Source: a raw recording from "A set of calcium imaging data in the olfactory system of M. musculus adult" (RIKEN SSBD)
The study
The authors use in vivo two-photon GCaMP imaging to record sensory neuron cell bodies, their axon terminals in glomeruli, and mitral/tufted cell dendrites and cell bodies. They compare activity during different nasal airflows (natural breathing, artificial sniffing, continuous flow) and during odors at several dilutions.

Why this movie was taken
It is one trial of an odor series pairing continuous with periodic (sniff-like) airflow; this is the continuous one. It shows mitral/tufted cells in the olfactory bulb (dendrites in glomeruli, inferred), with benzaldehyde 1:100000 (inferred from the file label). The odor itself may be pulsed. Stimulus times are not recorded; onset near 48 s, about frame 66, the first of six presentations, is inferred for the series. Both panels show the same 509 x 24 µm strip. Top: GCaMP fluorescence (variant not recorded; brighter when calcium rises), fixed contrast. Bottom: dF/F against the mean of 41-46 s, blurred: black no change, red +30%, yellow +80%, white +150% or more, blue -25%, cyan -50%. 188 frames, 0.106 s apart, each the mean of 3 scans, cover 41.0-60.8 s of a 315 s recording. Motion and bleaching are uncorrected and detector offset is not subtracted. The recording was not chosen for its content and may be uneventful.

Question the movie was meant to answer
Does mitral/tufted calcium signal change around the odor presentation under continuous airflow and, if so, where, when and in what direction?

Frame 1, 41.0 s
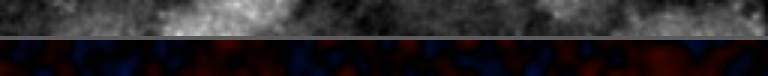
The mitral and tufted cells of the olfactory bulb are at rest here, about 7 s before the inferred first odor presentation. Each usually sends one apical dendrite into a single glomerulus, where it branches into a tuft and receives glutamate from the axons of sensory neurons expressing the same odorant receptor. Spikes and synaptic input raise dendritic calcium, which GCaMP reports. Periglomerular and short-axon cells inhibit the tufts and the incoming terminals, so an odor can either raise or lower calcium in a given glomerulus.

The brightest patch, left of centre, spans roughly 85 µm, a plausible size for one glomerulus full of labelled tufts; a broader, dimmer patch near the right end may be another. Their brightness reflects labelling density and focus as well as resting calcium, so it does not by itself mean stronger firing. Relative to baseline, the tissue shows only a weak mosaic of small rises and dips, including a faint rise in the right-hand patch, probably mostly noise with perhaps some spontaneous activity.

Sensory neurons also respond to airflow pressure, and sniffing normally imposes a rhythm on the bulb. Steady flow removes much of that nasal rhythm, so the trial asks whether dilute benzaldehyde alone shifts mitral/tufted calcium, and in which glomeruli.

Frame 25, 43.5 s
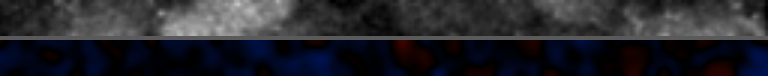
The mitral/tufted tufts are still at rest, and no glomerulus-sized patch moves to a new calcium level in these 2.5 s, still several seconds before the inferred odor onset. The largest fluctuation is in the right-hand patch, where GCaMP signal rises by about 5-7% on average from 42.3 to 42.5 s, up to about 20% locally along the outer edge, then sits about 3% below baseline by 42.7-43.1 s and is close to it again at 43.5 s. The left-hand tissue and the dim stretch between the patches also drift up and down, not in step with it.

A shared rise within one patch, held for about 0.3 s, could be a brief burst of spontaneous input to tufts of the same glomerulus, since sister cells share sensory axons and are electrically coupled. The tissue shifts by less than half a micrometre meanwhile, too little to explain it by sideways movement, though focus or noise could contribute. An odor response should exceed this range, last longer, and ideally recur with later presentations.

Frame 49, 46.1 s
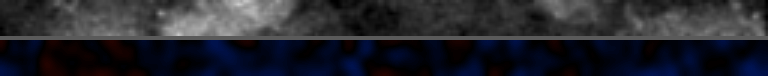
The mitral/tufted tufts remain at rest, with two brief fluctuations in one patch and no lasting change in calcium. In the small patch just left of the broad right-hand one, possibly another glomerulus only partly caught by the strip, GCaMP signal rises by about 8% at 44.4-44.5 s, is back at baseline by 44.6-44.7 s, and rises again to about 11%, locally 15%, at 44.9 s before fading by 45.1 s. The left-hand tufts brighten by only 1-2% with the first rise, then fall slightly below baseline.

Two short volleys of spontaneous sensory input, or leftover airflow-related drive, could excite these tufts twice within half a second. Sideways movement explains it poorly: the tissue across the strip moves by no more than about 0.2 µm at the two peaks, whereas several micrometres would be needed, and the broad right-hand patch shows no matching fall. A local focus change is harder to exclude.

This sets the size of a single pre-odor fluctuation that a benzaldehyde response would have to outlast.

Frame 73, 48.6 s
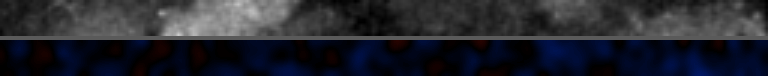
The mitral/tufted tufts show no clear odor response yet, although this interval reaches about 0.6 s past the inferred first onset. The broad right-hand patch fluctuates most: its GCaMP signal dips about 6% below baseline at 47.5 s, is up by about 3% near 47.8 s and by 2-3% at 48.2-48.3 s, and is about 3% below baseline again at 48.6 s.

That first rise comes just before the inferred onset, is smaller than the pre-odor one at 42.3-42.5 s, and does not last. It could be a short burst of sensory input shared by tufts of one glomerulus, or noise. At 47.8 s the neighbouring small patch is about 3% low while the broad one is high, but the tissue has moved by only about 0.2 µm and the two patches do not oppose each other consistently before the odor, so a sideways shift need not be involved.

Silence this early does not rule out a response. Benzaldehyde must travel down the tubing, dissolve in nasal mucus and drive the receptor cascade before tufts are excited, and at this dilution the drive is probably slow to build or weak.

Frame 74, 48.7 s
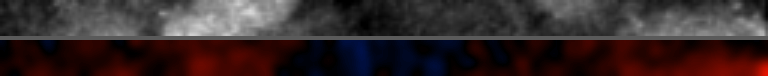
Calcium may be starting to rise in the mitral/tufted tufts of several regions at once, about 0.7 s after the inferred odor onset. Within one 0.1 s frame, GCaMP signal in the broad right-hand patch goes from about 3% below baseline to 8% above it on average, reaching about 30% only at its extreme outer end. The bright left-hand patch rises to about 7%, and the far-left tissue and the small patch to about 4%, while the dim tissue between the bright patches stays at or slightly below baseline, as parts of it already were.

If this is benzaldehyde, sensory axons are beginning to release glutamate onto tufts of more than one glomerulus, and spikes and synaptic input are raising calcium together. The two bright patches only just exceed their pre-odor peaks. The tissue has hardly moved sideways, but a focus shift could still brighten the labelled glomeruli together. The low signal between them need not mean inhibition. One frame cannot settle this; a response should persist or grow.

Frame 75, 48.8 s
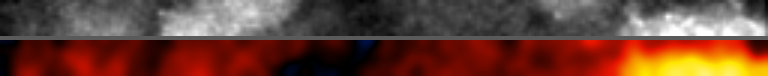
Mitral/tufted tufts in the broad right-hand patch have fired together, and this is the first event well beyond the pre-odor range. In one 0.1 s frame their GCaMP signal climbs from about 8% to about 60% above baseline on average, and to 80-100% along the outer edge, over about 95 µm. The steep inner border suggests one glomerulus being recruited, probably by benzaldehyde-sensitive sensory axons releasing glutamate nearly in step. External tufted cells and electrical coupling between sister dendrites could sharpen such an onset, but neither is visible here. The rise is strongest along the strip's outer edge, so the glomerulus probably continues beyond it.

The left-hand tufts and far-left tissue reach about 15%, the small patch about 18% and the dim middle tissue about 12%, each above anything it showed before the odor. These weaker rises could be modest input or out-of-focus dendrites; the narrow stretch next to the left-hand patch stays near 2%, so the brightening is not uniform. Sideways movement is only about 0.2 µm and cannot nearly double signal across a whole patch. About 0.8 s after the inferred onset, the timing fits odor, but repetition must confirm it.

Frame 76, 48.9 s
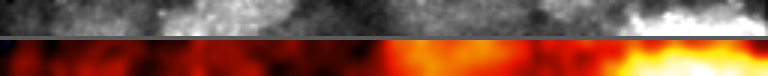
A second group of mitral/tufted tufts has now been recruited, about 0.1 s after the right-hand patch. In the dim tissue between the two bright patches, GCaMP signal jumps from about 12% to 46% above baseline on average, nearly 60% at its strongest, along about 80-90 µm, with a sharp border toward the left-hand patch. That width and edge suggest another glomerulus, dim at rest, so this tissue was not simply a gap. The right-hand tufts climb further, to about 93% on average and 140% along the outer edge.

The stagger probably reflects sensory axons with different receptors reaching effective drive at different times; in mouse juxtaglomerular cells, odor onset latency depends mainly on the glomerulus and spans about 150 ms (PMC6397951). Excitation spreading between glomeruli is possible but not shown. The small patch reaches about 27%, which may include out-of-focus signal from its neighbours.

The left-hand tufts hold their modest rise at about 15% without climbing. They may be receiving weak input, but they are not recruited as the other two groups are. Such selective, stepwise rises argue against shared movement.

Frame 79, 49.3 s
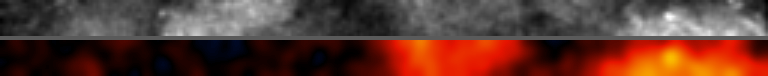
The two recruited groups of mitral/tufted tufts have finished a brief burst, and their calcium is now clearing. The middle group crests one frame after its jump, at about 62% above baseline on average and 80% at its strongest at 49.1 s, while the right-hand tufts are at their peak, near 96%. By 49.3 s GCaMP signal has fallen to about 31% and 41%. Both keep their borders as they fade, as expected if each is a separate glomerulus.

Losing half the signal in about 0.2 s is quick even beside GCaMP6f, whose dendritic transients take nearly 0.3 s to halve in hippocampal neurons (PMC5138832, from its reported ratios), so strong calcium entry probably ended around the crest. Periglomerular inhibition of tufts and sensory terminals, or a brief sensory volley, could stop it; neither is visible. Steady airflow therefore does not guarantee steady output. A pressure step at valve switching, or residual airflow pulsing, could also produce such a transient.

The left-hand tufts and far-left tissue fade together from 11-13% to 2-4%, and the small patch from about 25% to 5%, so these weaker regions also had a brief rise. Strong activation remains confined to two regions.

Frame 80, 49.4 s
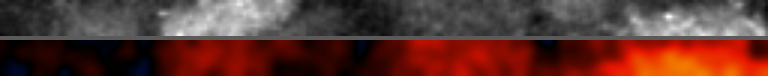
The mitral/tufted tufts of the bright left-hand patch may now be taking in calcium while the two strongly recruited groups are still clearing theirs. In one 0.1 s frame their GCaMP signal goes from about 2% to 13% above baseline, across most of the patch. If real, this is a third glomerulus with separate, weaker drive, perhaps from sensory axons less sensitive to benzaldehyde but responsive to airflow, or tufts rebounding as inhibition eases.

The size is close to this patch's first rise of about 15% at 48.8-48.9 s and more than twice anything it showed before the odor. A focus shift could also brighten such a well-labelled patch, although the other two groups and the far-left tissue do not brighten with it, which argues against shared movement. It needs to persist before it counts as recruitment.

The middle tufts fall to about 18%, while the right-hand tufts decline only slightly, from 41% to 36% on average. The right-hand group started higher, and its slower decay may also mean that some input continues there.

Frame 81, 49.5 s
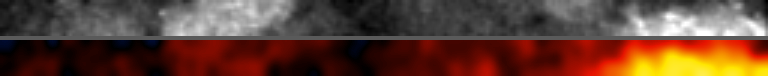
The right-hand mitral/tufted tufts have begun a second calcium rise. In one 0.1 s frame their GCaMP signal climbs from about 36% to 61% above baseline on average, and to about 80-90% along the strip's outer edge, where it is again strongest. Clearance alone cannot produce this, so new sensory input or renewed spiking is probably driving these tufts, about 0.6 s after their first sharp rise.

The middle group does not join in and keeps clearing, to about 11%, which suggests that drive to the two glomeruli has separated and argues against shared movement. Repeated drive could come from leftover airflow rhythm, fluctuating odor delivery, or local cycles of excitation and inhibition; two rises cannot separate these.

The left-hand tufts stay at about 12% for a second frame, so their rise was not a single-frame flicker and it began before the right-hand one. Weak drive, perhaps from airflow, is a reasonable reading. The small neighbouring patch rises to about 15%, possibly with signal spilling from the right-hand tufts.

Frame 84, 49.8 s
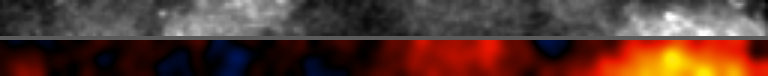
The right-hand mitral/tufted tufts have completed a second burst, and the middle group may be starting its own. GCaMP signal in the right-hand tufts crests at 49.6 s at about 87% above baseline on average, 130% at its strongest, is still about 76% at 49.7 s, then drops to 49%. Cresting again about 0.5-0.6 s after the first burst fits a renewed pulse of sensory or intraglomerular drive, now ending, better than one smooth odor response.

The middle tufts cleared to about 8% by 49.6 s, then rise to 11% and 18%, locally about 25%, keeping their border toward the left-hand patch. They again trail the right-hand group, but by about 0.2 s and more weakly, so the earlier idea that drive had separated may partly reflect a longer delay. Less effective sensory input or lingering inhibition could cause that.

The left-hand tufts fall from 10% at 49.6 s to baseline, ending a second weak rise of about 0.3 s that crested just before the right-hand group did. The far-left tissue also rose to about 8% at 49.6 s. Weak input timed to each burst is likelier than lasting recruitment.

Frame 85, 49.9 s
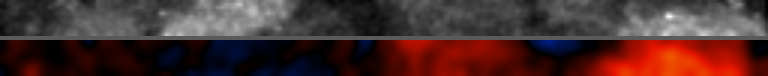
The right-hand mitral/tufted tufts are clearing calcium from their second burst, while the middle group loses little of its own weaker rise. In one 0.1 s frame, GCaMP signal in the right-hand tufts drops from about 49% to 27% above baseline, below the 36% from which the second burst began. Too little new calcium entry replaces the loss, so drive to these tufts has probably weakened sharply or stopped, through less sensory release or local inhibition.

The middle tufts stay near 15%, after 18% a frame earlier, across much the same extent as their first burst. That is several times their pre-odor range and supports a second recruitment of the same glomerulus, though far weaker than the first, perhaps because sensory terminals release less or inhibition lingers. The different pace of the two groups again argues against shared movement.

The neighbouring small patch dips by about 10% along one edge and the left-hand tufts stay slightly below baseline. Both are small, so neither establishes inhibition.

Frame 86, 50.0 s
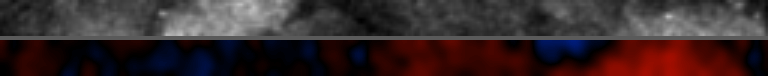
Calcium is now clearing from both recruited groups of mitral/tufted tufts, so the second burst is ending in each. In one 0.1 s frame, GCaMP signal in the right-hand tufts falls from about 27% to 12% above baseline, and the outer flank of the patch nears baseline while its core stays near 20%. The middle tufts drop from about 15% to 7%, so their second activation was brief as well as weak.

Calcium entry has probably slowed sharply or stopped in both glomeruli, leaving pumps and exchangers to remove what remains. A shared lull in sensory drive could do this, as could local inhibition; the frames cannot separate them. Losing about half the signal this quickly is steep for GCaMP, so a small focus change may add to it, although the left-hand tufts barely change.

The neighbouring small patch dips slightly further, to about 4% below baseline on average and 10% along one edge. That could be inhibition, but one frame at the strip's edge is weak evidence.

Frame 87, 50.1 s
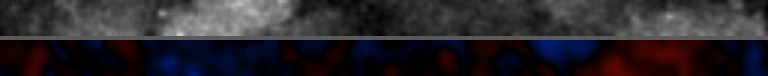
The mitral/tufted tufts of both recruited glomeruli are now almost back at rest, about 0.5 s after the right-hand group's second crest. GCaMP signal in the right-hand tufts falls within one 0.1 s frame from about 12% to 3% above baseline, and the middle group is at baseline on average. Little new calcium entry is offsetting clearance, so sensory drive has probably lapsed or local inhibition is holding it off. The left-hand tufts also slip slightly, to about 3% below baseline, so a small focus change or tissue shift may exaggerate this drop.

The neighbouring small patch has now sunk for a third frame, to about 6% below baseline on average and 10% along one edge. It falls alongside the right-hand tufts, so sideways movement that brightens one and dims the other does not explain it easily. Inhibition by periglomerular or short-axon cells is possible, but the dip is small and sits at the strip's edge, so it would need to last or recur with later presentations.

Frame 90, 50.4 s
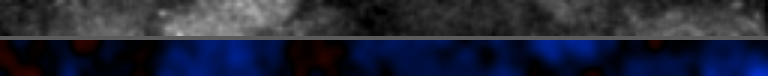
The mitral/tufted tufts of several regions have slipped below their resting calcium level together, so the second burst has given way to a shared dip. The right-hand tufts lose their last excess by 50.2 s and end about 6% below baseline. The middle group is about 5% below and the left-hand tufts about 8% below, with the narrow strip between those two and the far-left tissue staying within about 1% of baseline. Each dip reaches or passes the lowest value that region showed before the odor, though only slightly in the right-hand tufts.

Tufts can fall below rest only if ongoing activity kept calcium raised beforehand. Periglomerular or short-axon cells, driven by the bursts, could suppress that activity even in the weakly driven left-hand glomerulus, or a lull in airflow-driven sensory input could remove it. The tissue has also moved nearly 1 µm along the strip since the first burst; that alone should change these patches by only about 1%, but an accompanying focus change could dim several glomeruli together. Bleaching alone should be more gradual.

The small patch's dip, about 10%, now looks less specific than it did at 50.1 s, because its neighbours share it.

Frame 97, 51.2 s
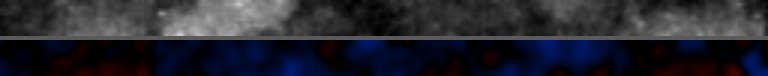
The shared dip in the mitral/tufted tufts deepens slightly, holds for about half a second and then begins to lift. GCaMP signal in the right-hand glomerulus stays about 5-8% below baseline from 50.4 to 51.0 s, then reaches about 2% below at 51.1 s and baseline by 51.2 s, with only its far end still low. The middle group bottoms at about 6% below near 50.6 s and returns to within 1-3% by 51.0-51.2 s, while the left-hand tufts ease around 50.6-50.8 s, dip again to 7% and end about 3% low.

Inhibition by periglomerular or short-axon cells wearing off, or sensory drive returning, would restore calcium this way. A focus change relaxing could also do so: the tissue, displaced along the strip since the first burst, moves partly back at 51.2 s, and the weakly driven left-hand tufts took part.

The small patch is still about 8% below baseline at 51.2 s, after reaching 11%, now for about a second, so its dip looks more distinct than the 50.4 s note suggested. Inhibition is possible, but one patch at the strip's edge cannot show it. No third burst has appeared.

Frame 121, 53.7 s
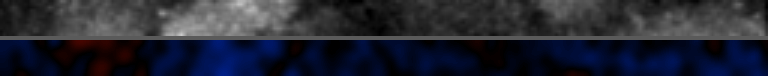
The mitral/tufted tufts stay quiet, with no third burst in any glomerulus, so strong activation remains limited to the two bursts between 48.7 and about 50 s. The recovery at 51.2 s is only partial: GCaMP signal in the right-hand tufts is about 5% below baseline again around 52.0-52.2 s, returns to baseline at 52.4-52.8 s, and is mostly 4-6% low afterward. The middle group stays within about 4% of baseline, with faint, passing rises.

The drive that started the bursts has evidently lapsed or is being held off, through odor ending, receptor adaptation or local inhibition.

The left-hand tufts, only weakly driven, dip to about 7% below baseline at 52.4 s and again around 53.1 s, and are about 6% low at 53.7 s. Lateral inhibition could do this, but so late and uneven a dip fits slow focus drift or bleaching at least as well. The small patch also stays about 3-9% low. The tissue holds its roughly 0.6 µm displacement along the strip, so movement may have altered focus slightly, but the small and right-hand patches show no consistent opposition that would point to sideways shift.

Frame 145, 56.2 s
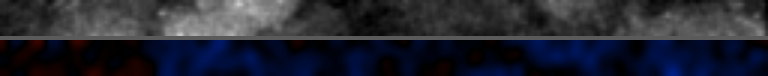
The mitral/tufted tufts remain quiet, with no third burst by 56.2 s, more than six seconds after the second one crested. GCaMP signal in the right-hand tufts mostly sits 4-8% below baseline, apart from a brief, partial return to about 1% below near 54.9 s. The middle group flickers 1-2% above baseline around 54.1-54.7 and 55.4-55.5 s, far short of its bursts.

The far-left tissue rises by about 4% on average, 10% locally, stopping at the border of the left-hand patch at 54.6-54.7 s, and has lost it by 54.8 s. Spontaneous input to another glomerulus is possible, but this is within the pre-odor range.

The left-hand tufts stay about 2-7% low without a trend. The small and right-hand patches are low together at 54.1 and 55.4 s, so sideways movement does not explain their dips. Reduced tonic firing could lower them, but slow focus drift or bleaching remains as likely; unsubtracted offset would hide such a loss in the dim middle tissue.

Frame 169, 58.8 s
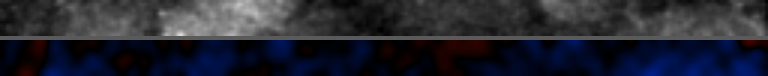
The right-hand mitral/tufted tufts show one small, brief calcium rise and then fall quiet again, about seven seconds after their second burst. GCaMP signal climbs from about 8% below baseline at 56.1 s to 1-4% above it at 56.5-56.7 s, and up to about 18% locally at the outer edge; by 56.9 s it is low again, and at 57.3 s it reaches 9% below. The middle group barely changes.

A short volley of spontaneous or airflow-driven sensory input could do this. The small patch and left-hand tufts stay low, and the tissue moves by no more than about half a micrometre, so shared brightening or a sideways shift explains it less easily. Its peak is no larger than the pre-odor rise at 42.3-42.5 s, so it is not evidence of a renewed odor response. The far-left tissue has its own brief rise, to about 6%, at 57.8-57.9 s, again ending at the left-hand patch and separate from the right-hand one, as independent spontaneous input to a different glomerulus would look.

The left-hand tufts dip furthest at 57.1 s, by about 9%, then ease to about 3% by 58.8 s, which argues against bleaching alone. Slow focus drift or weaker tonic input remains possible.

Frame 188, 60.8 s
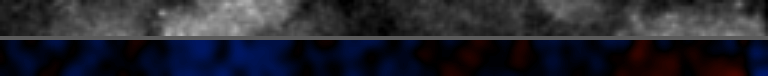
The mitral/tufted tufts end the movie without a third large burst. GCaMP signal in the right-hand tufts stays mostly 4-8% below baseline through 60.2 s, apart from a partial recovery to about 2% below at 59.4-59.7 s, then eases at 60.5 s and ends about 1% above baseline, at most 9% locally. The left-hand tufts are 6-7% low in those last frames, so shared brightening does not explain the recovery. A short spontaneous or airflow-driven volley could, but it is no larger than pre-odor fluctuations. The far-left tissue rises briefly by about 3% at 60.5 s.

Under continuous flow, then, calcium clearly increased in two probable glomeruli, in bursts beginning about 0.7-0.9 s after the inferred onset and over within about 1.5 s, with weaker rises of about 10-25% elsewhere. This selective timing fits benzaldehyde. In the matched periodic trial the same two regions respond in the same order, while ordinary airflow pulses move them by only about 10%, which makes a simple airflow transient a poor explanation for the large bursts. The weak later dips do not establish inhibition.

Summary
Mitral and tufted cells receive glutamate from olfactory sensory axons in glomeruli, where local interneurons inhibit both tufts and terminals; GCaMP reports the resulting dendritic calcium. From 41 to 48.6 s the tufts were at rest, with brief fluctuations of up to about 11% averaged over a patch and 20% locally. At 48.7-48.8 s, about 0.7-0.8 s after the inferred odor onset, the right-hand tufts rose to about 60% above baseline on average, then to 93-96%, with 140% along their outer edge. The middle tufts, dim at rest, followed at 48.9 s and crested near 62% at 49.1 s. Both then lost calcium until the right-hand group burst again, cresting near 87% at 49.6 s, and the middle group rose weakly, to about 18%, at 49.8 s. By 50.1 s both were nearly at rest. The bright left-hand tufts rose twice, by about 15% and 13%, around 48.8-49.1 and 49.4-49.6 s. Several regions sat 5-10% below baseline from about 50.3 s, recovering unevenly, and no third large burst followed. These regions are probably separate glomeruli, though glomerular borders are not labelled.

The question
Largely yes for increases. Calcium rose around the inferred first presentation under continuous airflow, strongly in the right-hand region and less in the middle one, between about 48.7 and 50.1 s. The frames at 48.8-49.1 s show the first burst and those at 49.5-49.9 s the second; both exceed the pre-odor range in both regions, although the middle region's second rise is small. The left-hand, far-left and small patches rise above their pre-odor range too, by 13-27%, which may include out-of-focus signal. Sideways tissue movement stayed under about 1 µm and cannot produce the bursts. In the matched periodic-airflow trial of an overlapping strip, the same two regions burst in the same order, by about 100%, whereas each artificial sniff moves them by only about 10%. This favours benzaldehyde over a simple airflow transient, but onset is inferred and no blank-odor trial was available. Decreases are not established: the dips are small, and the tissue shifted by 0.7-0.9 µm around the odor in both trials, so focus could contribute.

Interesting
1. The right-hand tufts burst twice, about 0.6 s apart, despite steady airflow. The periodic trial also shows two crests, at the same spacing as its artificial sniffs. There the left-hand patch follows every sniff by about 20% without a clear odor response, so it behaves like an airflow sensor. Here it is nearly still before the odor, yet rises twice just ahead of the right-hand crests. Residual airflow pulsing during odor delivery is therefore plausible; weak odor drive is the alternative. In anesthetized rats, continuous nasal flow gave no slow bulb rhythm (PMC3027679). My confidence is moderate. Recording nasal pressure and odor concentration through all six presentations, with blank-air trials, would test it.

2. The middle tufts trailed by about 0.1 s, then by about 0.2 s, and their second rise was much weaker, while the right-hand peak was largely kept. The periodic trial repeats the first lag and again lacks a second middle crest. Onset latency is known to depend on the glomerulus (PMC6397951). Sensory terminals there may depress more, or inhibition may linger. The difference is clear, its cause unknown. Imaging sensory terminals and tufts together, with and without GABA-B receptor block, would help.

3. Tufts fell below baseline after the bursts, including the left-hand group, while the far-left tissue and the dim strip beside the left-hand patch did not. The left-hand, middle and small patches dip in the periodic trial too, but so does the tissue position change. Loss of tonic drive or lateral inhibition is possible; my confidence is low. A calcium-insensitive reference dye, motion correction and interneuron silencing could separate these from focus drift.

